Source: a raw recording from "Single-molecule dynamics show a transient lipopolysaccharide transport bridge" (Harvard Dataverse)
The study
The authors follow single dye-labelled subunits (LptA, B, C, D or E) of the machine that carries lipopolysaccharide from the inner to the outer membrane, in bacteria inferred to be live Escherichia coli. Conditions across the collection include induction of LptC variants or an LptC-LptA fusion, and LpxC inhibition, with controls.

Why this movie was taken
It is one of many recordings made to track single molecules. Yellow to white is labelled LptB, the cytoplasmic ATPase of the inner-membrane complex (exact dye unknown). Cells carry arabinose-inducible LptC(G153R), whose binding to LptA is disrupted; whether it was induced is unknown because file names conflict. Blue is one inverted phase-contrast still, taken about 25 s earlier and repeated in every frame, so it cannot show change and may be offset. TIRF lights only the cell side next to the coverslip. There are 150 frames, 0.10 s apart (0 to 15.2 s), from a 51 s recording; the field is a spot-rich 30.7 µm crop at 0.080 µm per pixel. No stimulus is recorded. Frames are smoothed and background-subtracted, with fixed contrast and no bleach or drift correction. Spots may bleach, blink, leave the lit zone or be dye on the glass.

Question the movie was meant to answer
How do individual LptB spots behave over time in these cells, where are they, and do they move or stay in place?

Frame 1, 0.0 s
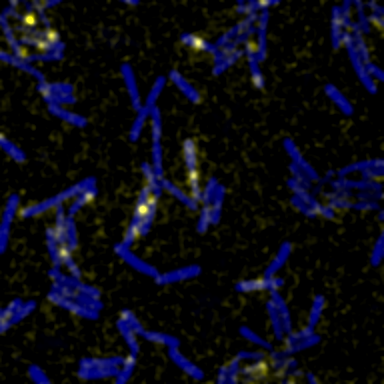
These rod-shaped cells, inferred to be E. coli, continually ship lipopolysaccharide to their outer membrane. In work elsewhere, two LptB ATPases sit on the cytoplasmic face of the inner membrane beneath LptF and LptG; ATP binding is proposed to squeeze lipopolysaccharide out of the membrane and onto the bridge, and hydrolysis to reset the transporter (PMC6703430). LptC passes it to LptA, which spans the periplasm to LptD and LptE in the outer membrane. A complex tied into that bridge should be nearly fixed: outer-membrane proteins are corralled in islands, and another inner-membrane protein, TolA, became equally immobile when linked to them (PMC5852019). An unbridged LptB complex should drift within the fluid inner membrane. LptC(G153R) binds LptA poorly, so if it was induced and joins the complexes it could shift LptB toward the mobile state. Induction is uncertain here, so the movie alone cannot attribute any motion to the mutant.

At the start, detectable LptB is sparse and uneven: many cells show no clear spot, while a few hold compact foci, including a very bright one in the central cell cluster with dimmer neighbours. One nearby rod carries LptB signal along much of its length plus a focus, perhaps several molecules or ones moving during the exposure. The brightest foci could be multiple dyes, or dye on the glass. Mobility cannot yet be judged.

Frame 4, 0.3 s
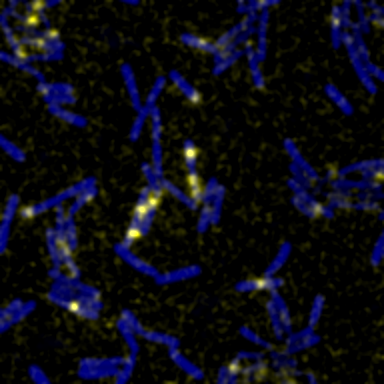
LptB seems to exist in at least two states here: some molecules stay put while others roam the inner membrane. The brightest focus in the central cluster holds its place over 0.3 s, as a bridge-bound complex would, though dye stuck to the glass would look the same. A focus in the lower left cluster appears at 0.1 s and then also stays.

Other cells look more dynamic. In the short horizontal rod, LptB signal spread along the cell condenses into one focus by 0.2 s, possibly a drifting complex that slowed or was captured. In the nearby upright rod the mid-cell focus stretches into a streak, then a bright focus appears near the far pole. A typical inner-membrane protein would move only a few tenths of a micrometre per frame, so this probably involves several molecules, or one entering the lit zone or unblinking, not a single jump. Neither state can yet be tied to LptC(G153R).

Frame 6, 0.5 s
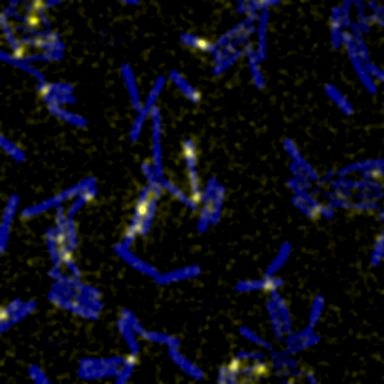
The LptB pool still looks mixed, with a molecule that seemed settled now moving. In the short horizontal rod, the condensed focus steps along the cell in every frame, about 0.6 µm in total from 0.3 to 0.5 s. That fits diffusion in the inner membrane and weakens my earlier suggestion of capture.

In the nearby upright rod, a focus near one pole persists while the mid-cell streak gives way to a spot at the opposite pole. One mobile complex could have travelled there, but several molecules sharing the cell is as likely.

The brightest central focus remains fixed through 0.5 s, as a bridged complex or stuck dye would. A second bright focus in that cluster becomes diffuse by 0.4 s, suggesting movement or loss. The lower-left focus also nearly vanishes in one frame, so its apparent stability was brief; bleaching, blinking or leaving the lit zone could explain this without the bridge coming apart.

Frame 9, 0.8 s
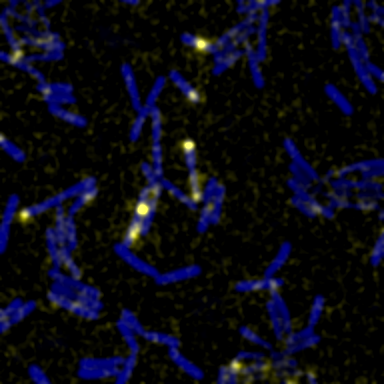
LptB continues to show both held and roaming behaviour, and single foci appear able to pause and move. The brightest central focus stays put but dims at 0.6 s, then grows brighter than before by 0.8 s. One steadily emitting dye would not do this, so several dyes, blinking or a second molecule arriving is likely. Its neighbour, diffuse at 0.5 s, gathers into a compact spot near the cell end at 0.6 s, then elongates back along the rod, as a membrane-diffusing complex would.

In the upright rod, the focus blurs at 0.6 s and re-forms about 0.5 µm away at the pole, while the opposite-pole focus persists until it dims at 0.8 s. Two foci at once mean at least two labelled molecules there. The short horizontal rod's focus dims in place at 0.6 s and leaves no compact spot at 0.7 s, so its pause lasted only about 0.1 s and gives no support for capture.

A focus emerges at the free end of a long left-hand cell, while both foci in the cluster below it fade, so bleaching, blinking or rapid motion keeps many sightings short.

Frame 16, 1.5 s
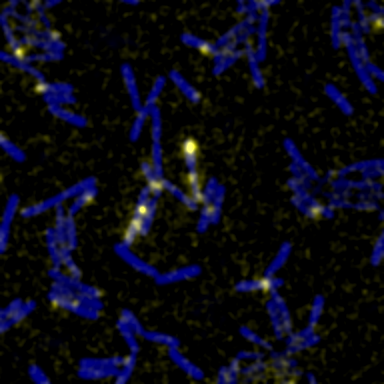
LptB continues to show long holds, short dwells and roaming side by side. The brightest central focus has now kept its place for 1.5 s, to within a few hundredths of a micrometre, while its intensity rises and falls. Free diffusion would have carried it away along the rod, so it is anchored, or is dye on the glass. Its neighbour gathers near the cell end, at times as two spots, then spreads along the rod by 1.5 s, so more than one mobile LptB is likely.

In the upright rod, a polar focus persists throughout, while signal along the rest of the cell shifts between streak and spots. Held and mobile LptB can therefore share one cell, although curvature at a pole may also make a confined molecule look fixed.

In the short horizontal rod, LptB is weak and spread until 1.0 s, then regathers from 1.1 s and is clearest at 1.4–1.5 s, close to where it paused at 0.5 s: a revisit, a blink or a second molecule. In the rod abutting the upper cell group, a bright focus creeps slowly toward that group, an intermediate pace between held and roaming. The long left-hand cell's end focus disappears and returns at the same site, which favours blinking or short excursions over bleaching.

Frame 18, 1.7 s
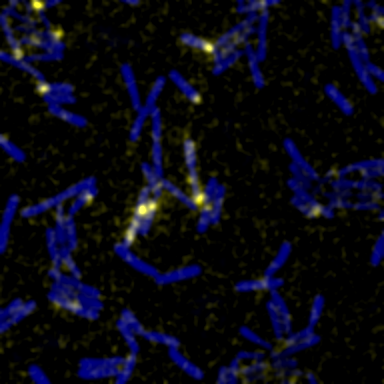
A long-held LptB focus has now ended, while mobile and newly visible molecules appear elsewhere. In the upright rod the polar focus stays bright through 1.6 s, then is gone by 1.7 s, leaving faint signal along that half of the cell. The opposite pole brightens from 1.6 s, while the first focus is still present, and lies about 4 µm away, too far for membrane diffusion in one frame. This is therefore not one complex crossing the cell. The first molecule or molecules probably bleached, blinked or escaped into faster motion, and the residual signal leaves room for release.

The brightest central focus still holds. Beside it, a compact focus appears at 1.6 s as a spot at the nearby cell junction fades; their separation, more than 1.5 µm, again favours different molecules. By contrast, LptB in the rod abutting the upper cell group shifts about 0.4 µm toward that group over 0.2 s, a distance compatible with inner-membrane diffusion.

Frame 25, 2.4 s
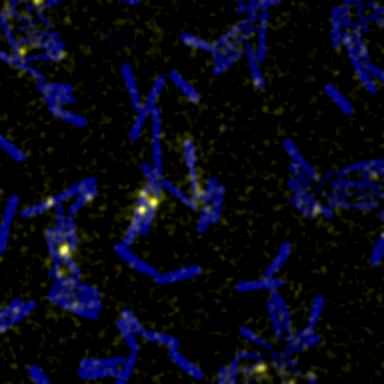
LptB keeps splitting into held and roaming molecules, and held sites now outnumber the single brightest one. That focus in the central cluster is still in place at 2.4 s, and a dimmer one beside the long left-hand cell also holds throughout, as do faint ones in the lower-left cluster and the right-hand cell group. All fit anchoring, although dye on the glass remains possible.

Past the anchored focus, LptB in the same cell group stays changeable. Toward the lower cell end two foci less than 1 µm apart trade brightness between 1.8 and 1.9 s, so two molecules are a safer reading than one moving inward. The outer is gone by 2.1 s and the inner by 2.2 s, as spots appear on the other side. A second bright focus settles there from 2.3 s, perhaps a newly slowed molecule, though continuity is not shown.

In the upright rod, the polar focus noted at 1.7 s dims at once, LptB gathers briefly further inside at 2.0 s, then spreads and fades: a short dwell, not stable binding. A bright focus emerges in the lower-left cluster at 2.3 s, probably by unblinking or entering the lit zone.

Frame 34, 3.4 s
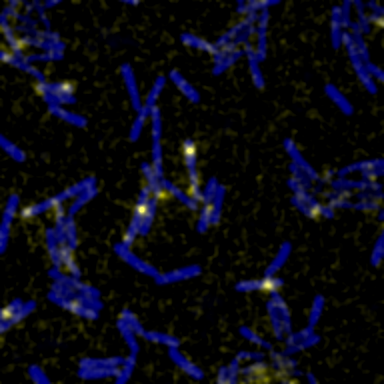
LptB here shows a state between held and roaming: slow creep. The bright focus in the lower-left cluster moves about 0.6 µm along the cells from 2.4 to 3.1 s, elongates, then dims at 3.3 s and is only diffuse signal by 3.4 s. That pace fits a large complex diffusing in the membrane or one loosely held, which then bleaches or escapes into faster motion. The residual spread leaves release possible.

The brightest central focus stays put, now for 3.4 s. A second focus just beyond it lies closer at 2.8 s and can no longer be separated by 2.9 s. It probably diffused to the same spot; binding there is not shown.

In the upright rod, LptB gathers at the far pole from 2.7 s, spreads along the cell at 3.1 s, then re-forms slightly inward, another short dwell. Elsewhere, a bright focus at the junction of two short rods peaks at 3.3 s. The held focus beside the long left-hand cell, fixed since the start, drops to background within one frame at 2.9 s without having moved. Such a loss in place is what a bleaching or blinking dye gives, so it does not show that the complex let go. No comparably persistent focus lies off the cells so far, which weakens the glass-dye reading of the held sites.

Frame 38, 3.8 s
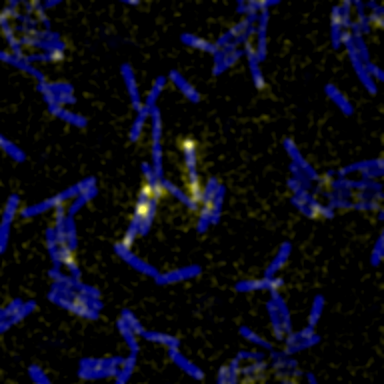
LptB continues to settle and disperse around one lasting anchor. The brightest central focus still holds at 3.8 s, as an anchored complex or stuck dye would. At the cell junction just above it, one spot strengthens at 3.6 s, a second joins it at 3.7 s, and by 3.8 s the second, about 1 µm away, dominates. One molecule changing place during the exposure could give this, but two molecules are as plausible.

In the upright rod, the far-pole focus creeps about 0.4 µm outward to the tip while signal remains at the opposite end, suggesting LptB loosely confined by the pole rather than rigidly bridged. The lower-left cluster's diffuse signal condenses again by 3.7 s, which weakens bleaching as the explanation for the earlier fade, if it is the same molecule.

The junction focus of the two short rods nearly vanishes by 3.5 s, and the long left-hand cell's end focus by 3.7 s; release, blinking and bleaching all remain possible.

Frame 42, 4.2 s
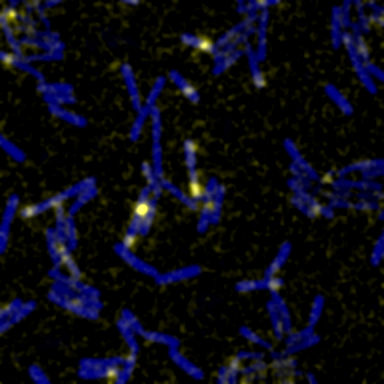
LptB at the tip of the upright rod ends its brief stay, which fits loose confinement there better than a lasting bridge. The tip focus stays bright through 3.9 s, then drops abruptly to diffuse signal at 4.0 s. LptB at the opposite end condenses into a compact focus by 4.2 s, but more than 3 µm away and from signal already there, so it is probably a different molecule.

The brightest central focus keeps its position through 4.2 s. The junction spots above it spread at 3.9 s and are lost by 4.1 s as the anchored focus brightens; one may have joined it, but blinking is equally possible. In the isolated short rod, newly visible LptB moves roughly 0.4 µm inward from the cell end between 4.0 and 4.2 s, consistent with membrane diffusion.

LptB reappears at the long left-hand cell's free end and, weakly, at the two-rod junction. Such returns favour blinking or revisits over permanent bleaching, though new molecules could also arrive.

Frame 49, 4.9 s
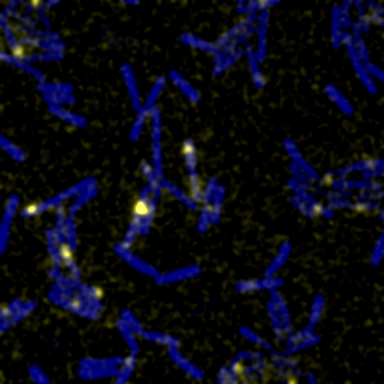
LptB keeps exchanging between short dwells and roaming, while the lasting central focus shows that its site holds more than a constant set of emitters. That focus dims at 4.4 s, then recovers in place and is brighter by 4.9 s. Blinking, or mobile LptB visiting an anchored molecule, would explain this; stuck dye that blinks remains possible. LptB at the lower end of that cell group compacts and peaks at 4.5 s but is mostly lost by 4.7 s. It lay about 3 µm away, so it did not reach the anchor in one step.

In the rod abutting the upper cell group, LptB creeps steadily about 0.7 µm toward the group from 4.1 to 4.7 s, then nearly vanishes. Steps of about 0.1 µm per frame are what ordinary diffusion of a membrane complex gives, so no tether is needed; bleaching, blinking or faster diffusion could end the sighting. In the upright rod, one end's focus fades after 4.4 s and the opposite pole's condenses by 4.8 s, about 3 µm away. Diffusion over several frames could contribute, but signal already at both ends favours separate molecules.

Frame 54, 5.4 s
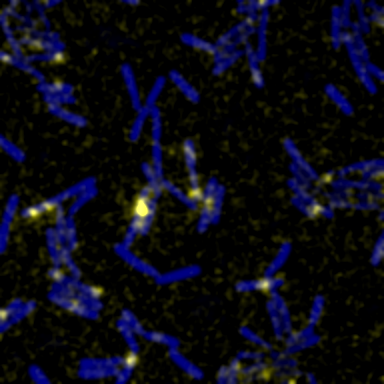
LptB in the upright rod occupies both ends at once, which settles that at least two labelled molecules are present and strengthens the earlier reading that one complex was not crossing the cell. A focus forms at the lower end by 5.0 s while the opposite-pole focus persists. Both dim by 5.2 s, leaving signal along the rod, and only the lower one is compact again at 5.4 s: short dwells rather than lasting bridges.

The brightest central focus stays anchored within about 0.2 µm. It elongates along the cell, shrinks at 5.2 s, then brightens again, consistent with mobile LptB passing close to a held molecule, or with several blinking dyes.

At the long left-hand cell's free end, LptB holds while a second spot gathers about 1.3 µm inward by 5.4 s, so held and roaming molecules probably coexist there too. The lower-left cluster's focus fades by 5.2 s; the spot appearing about 2 µm away is probably another molecule. In the short horizontal rod, LptB newly condenses into a focus near the junction.

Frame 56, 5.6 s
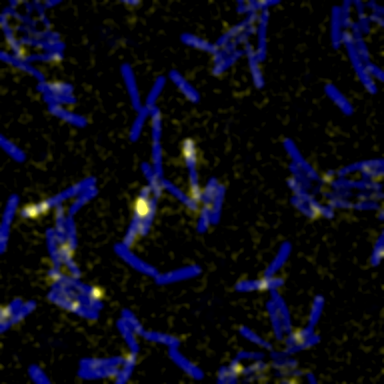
LptB in the upright rod keeps making short dwells at both ends. It condenses at both by 5.5 s, then by 5.6 s the lower focus gives way to weak, spread signal while LptB at the opposite pole stretches along the cell end. That stretching suggests a molecule moving within the pole, or two close together, rather than a rigid bridge; the lower one may have been released, blinked or bleached.

The brightest central focus stays anchored. A second LptB spot about 1 µm along the cell is resolved at 5.5 s and lost by 5.6 s, leaving faint signal toward the lower end, which supports mobile LptB passing near a held site.

At the long left-hand cell's free end, LptB still holds while its neighbour creeps perhaps 0.3 µm closer, slow enough for loose holding. A lower-left cluster focus brightens in place, probably by blinking or a new arrival. The short horizontal rod's focus nearly vanishes, then partly returns at the same site, so that loss was not permanent bleaching of everything there.

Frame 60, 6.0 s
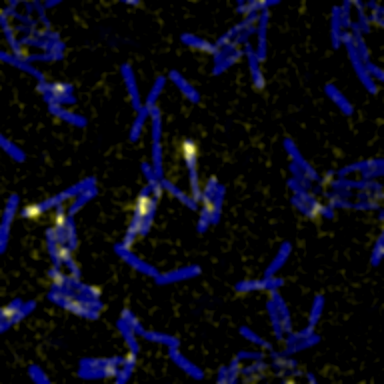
LptB at the main central anchor now appears at times as two foci, showing that more than one labelled molecule is there. At 5.7 s and again at 5.9–6.0 s a partner stands roughly 0.6–0.7 µm from the anchor along the cells, while at 5.8 s they are not separable. The anchor itself keeps its position, so a second molecule dwelling or blinking beside it is the simplest reading.

The long left-hand cell gives the clearest travel. At its free end the bright end focus weakens and ends at 5.8 s, while the inner neighbour moves outward frame by frame, about 1 µm from 5.6 to 6.0 s. It finishes compact near where the end focus stood. Its steps of 0.1–0.4 µm suit membrane diffusion, so a different molecule has replaced the first, which bleached, blinked or left.

LptB in the upright rod spreads inward at 5.7–5.8 s, then gathers again at the same pole, favouring loose confinement there. The lower-left cluster's bright focus nearly vanishes by 5.9 s, so that stay was short; a different focus emerges near the cluster's opposite end.

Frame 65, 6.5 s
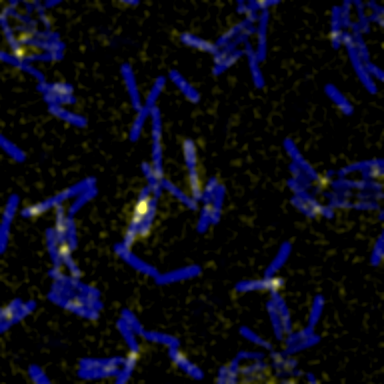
LptB in the upright rod leaves its polar dwell and spreads, the clearest sign in this interval of held molecules giving way to roaming ones. The polar focus is compact through 6.1 s and splits into two nearby spots at 6.2 s as LptB also gathers at the opposite end; by 6.5 s weak signal runs along the whole rod. That leftover signal suggests faster membrane diffusion, though partial bleaching is possible.

The main central anchor still holds while its upper partner is lost by 6.2 s, so the partner's stay was short. Near the tip of the adjoining rod, about 2 µm from the anchor, LptB is visible from 6.1 s, brightest at 6.4 s and fading at 6.5 s. Another focus about 1.2 µm along from the anchor appears at 6.4 s and remains more weakly at 6.5 s. The three foci are separate molecules, probably in two neighbouring cells.

At the long left-hand cell's free end, LptB fades gradually, nearly vanishes at 6.4 s and weakly returns. LptB also reappears at the two-rod junction from 6.4 s, again suggesting revisits or blinking.

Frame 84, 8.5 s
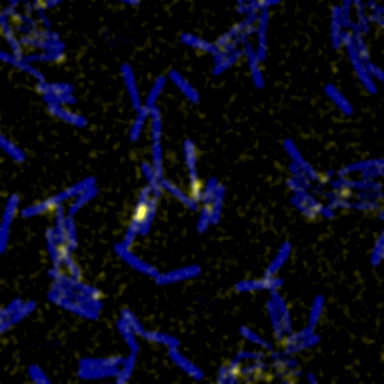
LptB in the upright rod gathers again from the spread state into polar dwells, so the loss of its focus by 6.5 s was not permanent bleaching of the whole pool. A focus stands at the upper pole by 7.5 s and is joined by a brighter one near the lower end at 7.9 s. By 8.2 s only the lower one remains, elongated and then dimmer. At more than 3 µm apart when both were bright, the two are separate molecules pausing briefly, which fits loose confinement better than a stable bridge.

The main central anchor stays within about 0.2 µm. LptB around it resolves as a bright pair roughly 1 µm apart at 7.1 s, with a third spot near the cell end, yet only the anchor remains at 7.5 s. It re-brightens by 7.9 s, so its partners are again transient. In the lower-left cluster, a dim focus fixed in place for more than 7 s drops in one step at about 8.1 s, as a single bleaching dye on a held molecule would.

In the long left-hand cell, LptB dwells about 2.3 µm inward of the free end from 7.5 to 8.5 s, close to where a spot gathered at 5.4 s.

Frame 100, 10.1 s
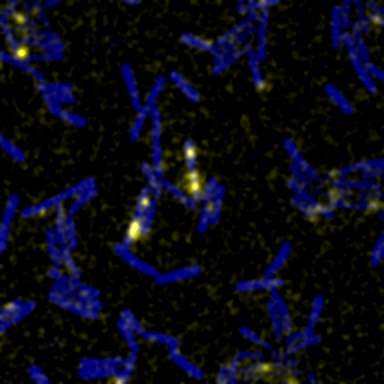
The brightest LptB hold has now ended, after about 9 s in which it stayed within roughly 0.2 µm. The central focus is bright in place through 9.1 s; at 9.2–9.3 s it is weaker and displaced a few tenths of a micrometre toward the lower cell end, beside a second focus lower down, and by 9.4 s only the lower one remains. Release followed by slow diffusion would look like this, as would bleaching of the anchored dyes beside a newcomer. A compact focus at 9.6 s, about 0.8 µm above the old site, stands near where a partner was seen at 7.0–7.2 s, so it is more likely another molecule than the escaped one. Dimmer held foci, in the right-hand group and in the paired rods beside the upright rod, remain fixed, so holding persists elsewhere. The bright focus at 10.1 s, about 2.4 µm from the upper one, continues the lower LptB.

In the long left-hand cell, LptB leaves its dwell and creeps about 1 µm toward the free end by 9.9 s, then dims at 10.1 s, which fits slow membrane diffusion. LptB in the upright rod spreads, gathers low by 9.8 s, and shows three foci at 10.1 s, suggesting three molecules.

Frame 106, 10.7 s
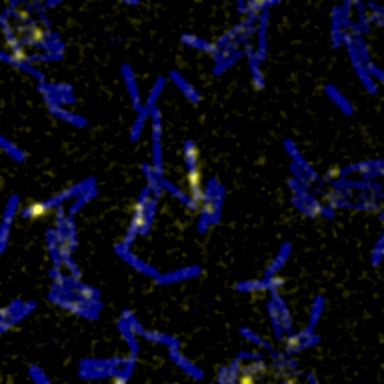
LptB in the long left-hand cell keeps creeping outward rather than entering a new fixed hold. Its focus, faint at 10.1 s, is bright again from 10.2 s close to the same place, elongates at 10.3–10.4 s, then is compact from 10.5 s while moving roughly 0.3 µm toward the free end, now about 1.4 µm away. The continuous path since 7.5 s favours one slowly diffusing complex whose dye blinked or briefly left the lit zone, although a second dye switching on would look similar.

In the central group, the bright lower focus drops sharply by 10.2 s and recovers by 10.4 s, when the upper one blurs, ending its short stay. Two foci then stand 1.0–1.4 µm apart from 10.5 s, probably LptB moving between dwells, though identities are uncertain.

In the upright rod, a bright focus at mid-cell persists through 10.7 s beside a weaker one toward the upper pole. After 10.4 s it starts back toward the lower end. Dwelling is therefore not confined to poles, which weakens curvature as the sole explanation.

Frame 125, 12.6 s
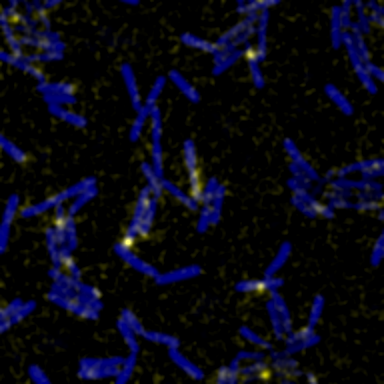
LptB in the long left-hand cell ends a slow journey that has been followed for almost 5 s. The focus reaches about 0.8 µm from the free end at 11.4 s, drifts back inward about 0.4 µm, and is still compact at 12.2 s before fading by 12.4 s. A separate focus about 1.3 µm farther inward is visible from 12.1 s, while the first is still present, so the signal there is another molecule and not the first one dispersing. Wandering of this kind suits membrane diffusion in a cell end better than rigid capture; how it ended is not shown.

In the upright rod, the mid-cell LptB creeps about 0.7 µm into the lower end by 11.3 s, in steps of 0.1–0.3 µm, while the upper focus stays. The upper one is favoured at 11.6 s, then both spread and dim.

In the central group, a dim focus wanders within a few tenths of a micrometre until about 12.3 s. A brighter one appears at 12.1 s nearer the cell end; the two coexist, so they are different molecules, and the brighter then shifts about 0.4 µm outward. In the short horizontal rod, LptB is bright at the same place at 11.0 and 12.6 s, supporting blinking or a revisited site.

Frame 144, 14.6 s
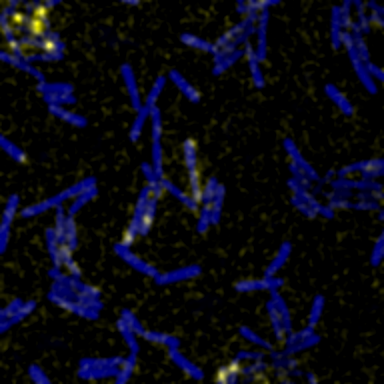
LptB in several cells returns to places it recently occupied, suggesting repeated short dwells rather than permanent binding. At the lower end of the central group, the bright focus nearly vanishes by 13.0 s as weak signal lies farther inside, reappears at that end from 13.1 s, is brightest at 14.1–14.2 s and stretches along the cell at 14.3 s. By 14.6 s it is weaker and a second focus stands about 2 µm away, in the adjoining rod, so at least two molecules in two cells are present. A loosely confining cell end would explain the returns, as would blinking.

The short horizontal rod's LptB spreads by 13.3 s, refocuses near its old place at 14.0 s, then is lost. In the upright rod, LptB gathers at mid-cell from 14.0 s while some sits at the lower end; by 14.6 s mid-cell is weak again, another non-polar dwell.

Two long holds end in place: the focus in the paired rods beside the upright rod drops to background at about 12.7 s, and one in the right-hand group at about 14.2 s after more than 14 s. Loss without movement suggests bleaching or blinking. In the crowded upper-left group, several foci become visible together by 14.6 s, some between the cell outlines, where dye on the glass cannot be excluded.

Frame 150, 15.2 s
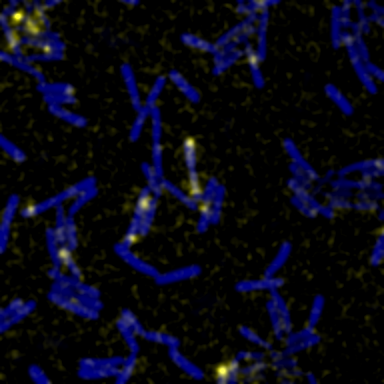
LptB ends the recording still exchanging between short dwells and spread signal in the brightest cells, beside a small held pool. In the central group, the focus in the adjoining rod creeps about 0.6 µm toward that rod's lower end by 15.0 s and is lost by 15.2 s. Another appears higher up and moves perhaps 0.7 µm inward from 15.0 to 15.2 s. Both coexist with a returning lower-end focus at 15.1 s, so the group has at least three labelled molecules, and that pace fits membrane diffusion.

The upright rod shows three foci at 15.0 s, supporting the three molecules suggested at 10.1 s; only the polar one remains compact at 15.1 s. LptB also returns to the long left-hand cell's free end, while a lower-left focus settles and stays for about 0.5 s. A focus returns at the held site in the paired rods beside the upright rod, so its loss there was not permanent.

Overall, LptB here is both mobile and held. Several foci, including the brightest, kept one place for about 8 to 14 s, as bridged complexes would, while others crept or roamed. Without known induction or a control, LptC(G153R) cannot be credited, and blinking and bleaching blur dwell times.

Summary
In work elsewhere, LptB ATPases power lipopolysaccharide extraction beneath LptF and LptG, and LptC and LptA complete a bridge to the outer membrane. A bridged complex should be nearly fixed, while an unbridged one should diffuse in the inner membrane. Here LptB showed held, creeping and spread states from the start. The brightest central focus kept its place to 9.1 s, with its intensity rising and falling, and was gone from that site by 9.4 s. Dimmer foci also held still: one beside the long left-hand cell to 2.8 s, one in the lower-left cluster to about 8.1 s, and one in the right-hand group to about 14.2 s. In the upright rod, LptB repeatedly condensed at poles or mid-cell and dispersed again. Simultaneous foci showed at least two labelled molecules there, and probably three at 10.1 and 15.0 s. In the long left-hand cell, one focus could be followed from 7.5 to 12.3 s as it crept toward the free end and back slightly. At 15.2 s LptB still occupied both ends of the upright rod, with signal between them.

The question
The movie answers partly. LptB foci lie along cells, at poles and at mid-cell, and they both stay and move. The held foci wander only by about the localisation error, and their mean squared displacement barely grows between 0.1 and 0.4 s. Movement is best supported by chains of small steps: about 0.6 µm in the lower-left cluster from 2.4 to 3.1 s, 0.7 µm in the rod abutting the upper group from 4.1 to 4.7 s, and the long left-hand track. Most such tracks give roughly 0.03–0.2 µm²/s, slow but compatible with diffusion of a membrane complex, so creep need not mean a tether. Spots several micrometres apart are better read as different molecules. Mobile and held fractions remain unknown, because fast molecules blur and still ones stand out. Blinking and bleaching obscure dwell times. With induction unknown and no control, LptC(G153R) cannot be credited.

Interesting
First, a held pool persists. Several fixed foci lie over cells and kept their places for about 8 to 14 s, and most vanished without moving, as bleaching dyes on immobile molecules would. Nearly all bright foci lie on or beside cells, which with a narrow margin cover about a third of the field, and no persistent focus lay clearly off them. That argues against glass-bound dye, although dye stuck to cells remains possible. Confidence in holding is high, in bridging low; co-imaging labelled LptD and lower-power time-lapse to outlast bleaching would help.

Second, LptB in the upright rod often gathers near its ends. Polar confinement is possible, but projection and lit-zone geometry could mimic it. Confidence is low to moderate; map many tracks against simulated diffusion on the cell surface.

Third, the upright rod repeatedly shows LptB while several isolated rods show little or none. Cells may differ in LptB labelling, dye entry or envelope integrity, or simply in contact with the coverslip. The difference is clear here, the reason unknown; pair total LptB measurement with a viability dye and widefield imaging.

